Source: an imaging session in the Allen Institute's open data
# A visual cortex neuron that receives the stimulus but fires mostly on slow surges of input

The dendrites of this neuron carried an excellent report of what the mouse was seeing. From the glutamate arriving on them during a single two-second trial, the direction of a moving grating could be identified 89% of the time, out of eight possibilities. The cell body showed no reliable preference. Averaged over the session, it fired about five times a minute whether the screen showed a grating or plain grey.

Its firing mostly followed something else. When the mouse kept still for long enough, the cell's inputs usually began to rise and fall together about once a second, in surges several times larger than the average response to a grating. The neuron fired mostly on those surges. Gratings seemed to lower its firing during surging and raise it at the steadiest times. This session therefore shows, from the input side, how a cell can be classed as visually unresponsive while hundreds of its input sites respond to vision.

## The cell and the experiment

A neuron in the upper layers of primary visual cortex collects thousands of excitatory synapses, from its neighbours, from deeper layers and from distant areas. Each can release glutamate when its axon fires. The neuron combines that excitation with inhibition and only occasionally reaches threshold. Most recordings see the resulting spikes. Here both ends were visible.

The cell lay about 97 µm deep in the left primary visual cortex of a four-month-old male wild-type mouse. That places it near the top of layer 2/3, and it was probably a pyramidal cell. A green sensor, iGluSnFR4s, reported glutamate arriving at its membrane; in other work this sensor family detects the release of single vesicles (Nature Methods, 2025, PMC12904790). A red sensor, RCaMP3, reported calcium in the cell body, a proxy for firing.

A SLAP2 two-photon microscope followed 830 glutamate sites on 35 stretches of dendrite, about 50 times a second for 19 minutes. The sites lay in two separately scanned fields, within roughly 130 µm of the cell body. A site is a spot of release, and several neighbouring sites may reflect one synapse. "Total glutamate" below means the green signal over everything imaged. Signal sizes are percentage changes in fluorescence, not synaptic currents.

The head-fixed mouse had no task. It saw full-field gratings drifting at two cycles per second in eight directions, 40 times each, along with 40 blank trials. Each lasted two seconds and was followed by at least one second of grey. The mouse never ran, but it fidgeted, rocking its wheel about 6% of the time. All measurements below come from this one cell.

## 1. The input broke into slow surges when the mouse kept still

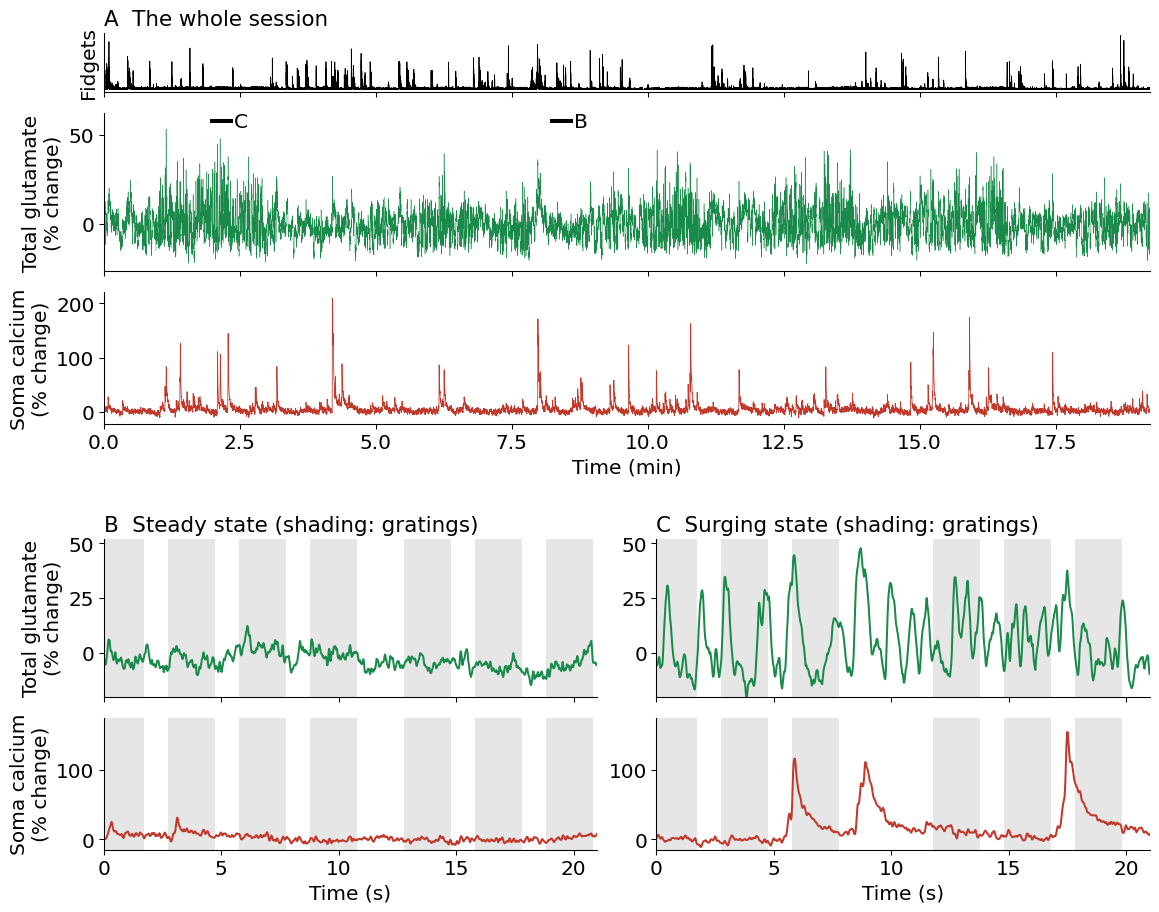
The input drifted between two regimes (panels A to C). I call the third of the session with the weakest slow fluctuations the steady state, and the third with the strongest the surging state. They are the ends of a continuum.

In the surging state, total glutamate peaked 1.0 times per second, against 0.2 in the steady state. A typical surge rose 20% from the adjoining lull and was 0.34 s wide at half height, a width that includes the decay of the sensor. Five long episodes of surging lasted between 35 and 116 s.

Nearly the whole sampled tree took part. Fully 95% of sites followed the surges measured in the other field, and the totals from the two fields correlated at 0.97. The average correlation between two individual sites tripled, from 0.04 to 0.13, as the definition of the states partly implies. Each site thus kept much of its own variability, but the shared part dominated once hundreds were added together.

The surges grew as the mouse stayed still. Fluctuations between 0.5 and 3 Hz had a standard deviation of 3.4% within two seconds of a fidget, and 8.0% after 20 to 40 s without one. Gratings were not needed, since surges continued on the grey screen at 0.9 per second. Brain movement is an unlikely source: the tissue moved less from side to side during surging, and its measured displacement explained about 12% of the fluctuation.

Cortex is known to alternate between collective activity and silence during quiet waking and slow-wave sleep. The usual account is that recurrent excitation ignites the network, and adaptation or synaptic depression shuts it down, once arousing neuromodulators have ebbed. These surges are probably that rhythm as one dendritic tree receives it. Head-fixed mice often fall asleep, and can do so with their eyes open (eLife, 2020, PMC7758068). This mouse may have dozed, but no pupil or electrical recording was available to tell.

## 2. The inputs were well tuned, but their sum was not

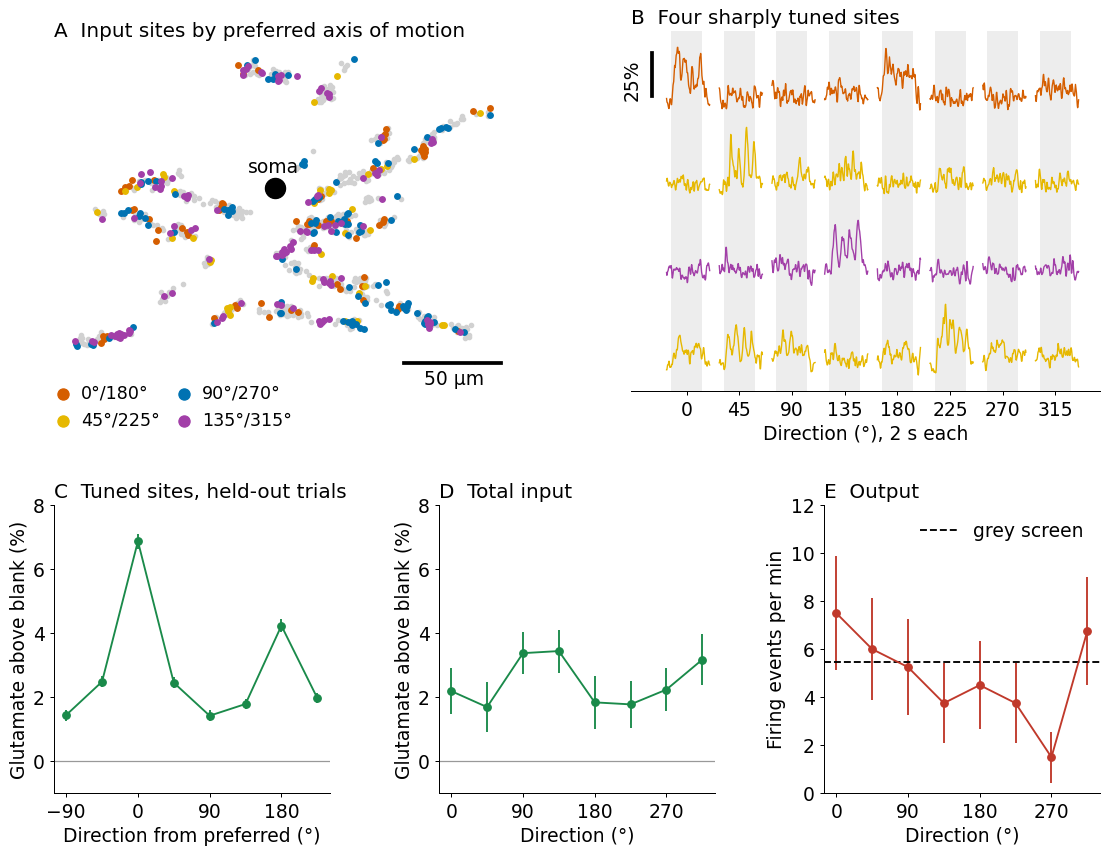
Of the 830 sites, 327 (39%) distinguished among the grating directions, where chance would give about eight. On trials not used to choose their preference, these sites rose 6.9% above blank for their preferred direction, 4.2% for the opposite direction and 1.4% for the perpendicular ones (panel C). Some responded almost exclusively to one direction (panel B). The direction-specific response reached half its size about 170 ms after the grating appeared. Only ten sites were suppressed by gratings overall.

About half of all sites, 433, pulsed in time with the passing bars. This is the behaviour expected of axons from simple cells or the thalamus, which are sensitive to the position of light and dark in their receptive fields.

Much of this structure cancelled in the sum. Every axis of motion had its sites, intermingled across the tree (panel A). There was a bias, with two adjacent axes claiming 66% of tuned sites. Even so, total glutamate rose only 1.7 to 3.4% above blank depending on direction, with a mean of 2.5%. It leaned toward those two axes, but the eight directions did not differ reliably (panel D). The pulses also arrived out of step, so that their sum kept only 15 to 58% of the size it would have had in unison. The coming and going of gratings explained about 3% of the moment-to-moment variance in total glutamate.

The likely reason is convergence. A cell that samples axons with many preferred directions and receptive field positions gets a different set of active synapses for each grating, but about the same amount of glutamate.

## 3. The cell body fired mostly on surges

The cell body produced 99 calcium events, which I treat as spikes or bursts. Twenty-three were large, exceeding 50%, and the largest reached about 210%. Calcium rose in the dendrites of the other field in 89% of events, as expected if spikes spread back into the tree.

Over the whole session, the cell fired 4.9 times per minute during gratings and 5.5 times per minute on grey. The ratio was 0.89, with a 95% interval of 0.60 to 1.32. No direction was reliably favoured (panel E above; p = 0.42), although so few events could hide moderate tuning.

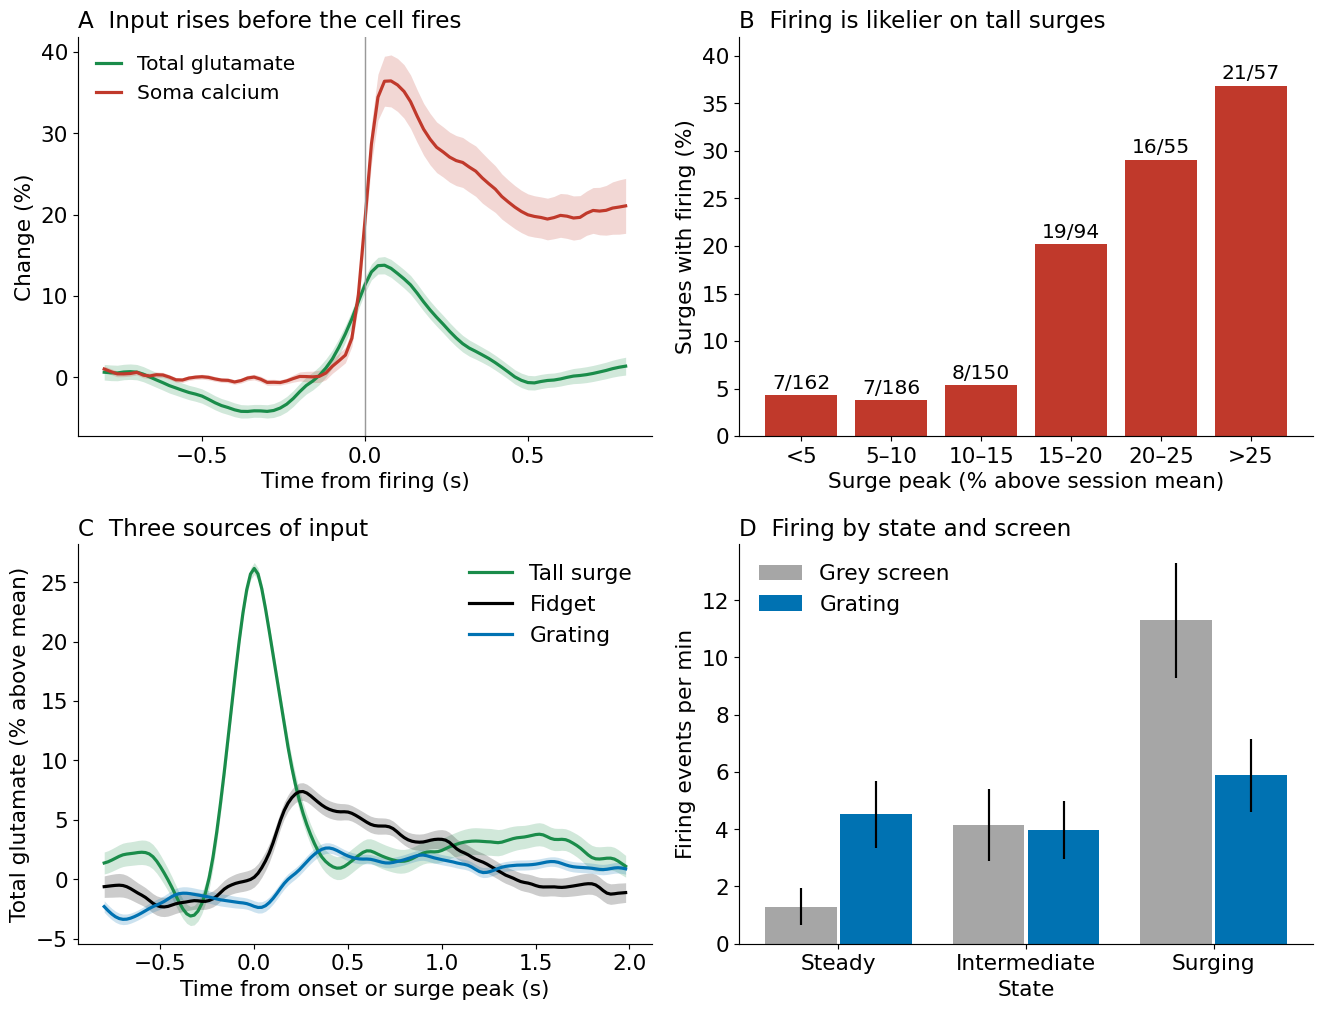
Surges predicted firing much better. Seventy of the 99 events, and 21 of the 23 large ones, fell in brief windows around a surge peak, although those windows covered only 26% of the session. On average, glutamate began climbing out of a lull about 300 ms before the event. It was already 6% above its mean 60 ms beforehand, when calcium had barely moved (panel A). Light leaking between the two colours cannot explain this: calcium contributed only about 2 points of the 13% glutamate peak, and the link survived a threefold overcorrection for leak in the other direction.

The relation resembled a soft threshold (panel B). Surges peaking less than 15% above the session mean came with firing 4% of the time (22 of 498). Tall surges, peaking at least 20% above it, did so 33% of the time (37 of 112). Of those tall surges, 102 belonged to the surging state. Accordingly, the cell fired 55 times in that state and 18 times in the steady state. The contrast was smaller but still present, 44 against 24, when the state was judged only from the seconds before each event.

The simplest mechanism is that this cell rests far from threshold and needs many inputs at once. At its peak, the average grating supplies roughly a sixth of the glutamate rise of a tall surge (panel C). Total excitation is not the whole explanation, because two thirds of tall surges failed and 29 events came without a surge.

## 4. Gratings seemed to push firing in opposite directions in the two states

The flat session average may hide two opposing visual effects (panel D above). In the steady state, the cell fired 4.5 times per minute during gratings and 1.3 on grey. In the surging state the order reversed, with 5.9 during gratings and 11.3 on grey (p = 0.02 for the difference between states). The reversal held when the state was judged from the preceding seconds, but was not reliable when time since the last fidget stood in for state. It was unpredicted and rests on few events, so it is tentative.

Tall surges were about equally common during gratings and grey, yet they came with firing 22% of the time during gratings (13 of 60) and 46% on grey (24 of 52; p = 0.009). The evidence was weaker across all surges once their height, rise and state were allowed for (p = 0.02 to 0.16, depending on how surges and events were counted).

My guess is that a full-field grating recruits both excitation and inhibition, which the glutamate sensor cannot see. Against a steady background the excitation occasionally fires the cell, while during surging the inhibition blunts the stronger drive of the surges.

## 5. A fidget raised glutamate more than a grating did

Small movements were a third source of input. Across 81 fidgets that followed at least three seconds of stillness, total glutamate peaked 7.6% above its mean, 0.26 s after the wheel began to move, and subsided over about a second (panel C above). The rise was equally large on the grey screen. In all, 486 sites (59%) increased their signal and fewer than ten decreased it. Some sites were consistently more affected than others, and their strengths correlated at 0.78 between separate sets of fidgets.

A shift of the tissue should have changed both colours, but the corrected red signal in the dendrites barely moved. About three quarters of the response at the activated sites also remained after allowing for measured brain motion.

This input did not usually fire the cell. Seven fidgets were followed by an event within a second, and chance predicts seven. There were notable exceptions, since two of the three largest calcium events came during bouts of movement.

Movement-related activity is well known in mouse visual cortex. Here it appears at the synapses of a mouse that never ran. It could come from motor or arousal pathways acting through local neurons, or from eye movements accompanying the fidget. The recording cannot separate these.

## 6. Even the least visual sites carried both vision and state

For 231 sites (28%), taken one at a time, the gratings produced no detectable tuning, no overall change and no pulsing with the bars. These sites were about as bright as the rest, and they were active. Among them, 91% followed the surges, compared with 96% of visually responsive sites. Fidgets drove 56% of them, compared with 60% of the responsive sites.

They were not blind to the gratings, however. Pooled together, such sites identified the direction on about half of held-out trials, four times chance.

The inputs therefore did not divide into one visual population and another that reports the animal's state. State and movement reached both groups almost equally, and visual selectivity ranged from strong to faint. The faint sites may belong to neurons that need a different stimulus and meanwhile fire with the network. Signal spreading from nearby synapses could contribute to both their visual and their shared responses.

## 7. The visual message survived the surges but faded in the lulls

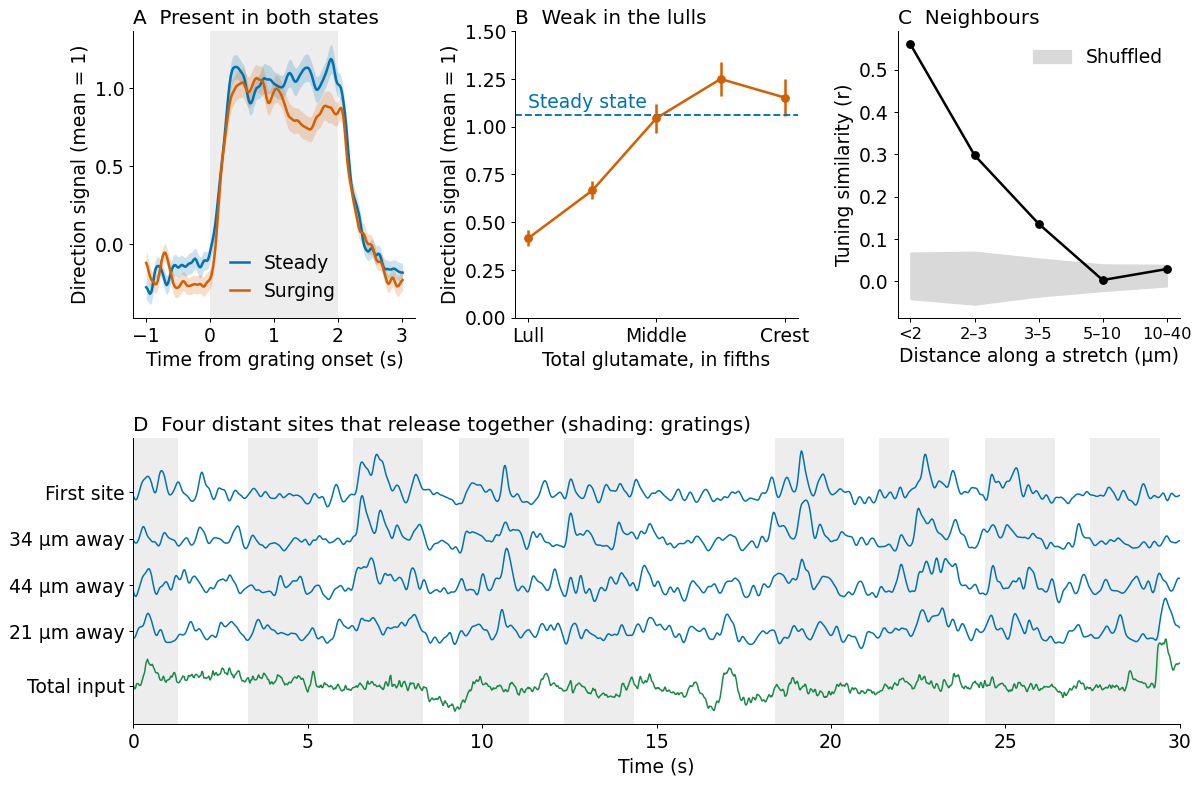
Such large waves might be expected to erase the visual message. They did not. The pattern across sites identified the direction on 86% of trials in both the steady and the surging state. The direction signal, meaning the strength of the site pattern specific to the grating shown, was only about 14% weaker during surging (panel A).

That average conceals rapid gating (panel B). In the deepest fifth of the surging state's fluctuations, the direction signal fell to 0.42 of its session average. In the top two fifths it reached 1.15 to 1.25, at least as strong as in the steady state. Thus the surges did more than add a common offset to every site. The tuned axons themselves seem to have quietened in the lulls and resumed on the crests. This is what would be expected if many came from cortical neurons caught in the same rhythm. A two-second grating spans about two crests, enough for the message to get through.

The direction signal was strongest in the intermediate state, at 1.12 times its average. An optimum at intermediate arousal has been reported in auditory cortex (preprint, 2024, PMC11014582). Support here is partial. When the state was judged from the seconds before each trial, the peak in signal strength remained, but accuracy was flat at 89 to 90%.

The inputs adapted little overall. The direction signal fell about 5% from early to late in a grating, a loss confined to the surging state, where it reached about 18% (panel A). Across the four quarters of the session, accuracy stayed between 88 and 93%, and the signal, if anything, grew, even as the green fluorescence faded by 13 to 20%.

## 8. Shared tuning was very local, apart from a few distant partners

Tuned sites within 2 µm of each other had similar tuning curves, with a correlation of 0.56. The similarity fell to 0.14 at 3 to 5 µm and was gone by 5 to 10 µm (panel C). A stretch of dendrite therefore had little common preference. The short-range likeness could reflect small clusters of synapses, but the microscope pooled light over strips about 4 µm long, and one release site seen as several spots would produce the same result. Keeping only sites more than 3 µm apart left 238, of which 42% were tuned, so this duplication does not inflate the tuned fraction.

Distant sites were almost independent once the surges and average stimulus responses were set aside. There were rare exceptions. Among about 318,000 pairs more than 20 µm apart, roughly 70 kept a correlation above 0.1 in both halves of the session, a count that halves or doubles with how much shared activity is set aside. None did so when the traces were shifted in time. In the 29 pairs with both partners tuned, preferences were shared, with a tuning correlation of 0.46 against 0.01 for distant pairs in general.

Nearly half of those tuned pairs came from one group, which spanned four stretches of dendrite, 21 to 68 µm apart (panel D). Its members fluctuated together with correlations of 0.16 to 0.36. Most were driven by fidgets, but they stayed nearly as coupled when the mouse was still and the screen grey. Of the four shown, three preferred the same direction and the fourth was broadly tuned. They could be contacts from one branching axon. They could equally come from a few tightly coupled neurons, since similarly tuned cells in mouse visual cortex are known to connect preferentially. Many other linked sites were also driven by fidgets, so shared movement input or residual motion may be what joins them.

## What this neuron shows

In this session the grating shaped which inputs were active, while the state of the network largely determined how much input arrived at once. This cell's firing mostly followed the amount. Its flat average response concealed plenty of visual input, and perhaps visual effects of opposite sign in different states.

It should therefore not be called a non-visual neuron. It was offered one spatial frequency, one speed and one very large stimulus size, in a mouse that may often have been drowsy. Its distant dendrites and all of its inhibition went unobserved, and isolated spikes may have been missed. My guess is that a smaller or better-matched stimulus would recruit enough of its inputs together to fire it reliably. During these 19 minutes, the surges, probably the cortex's own slow waves, were the best predictor of its firing.

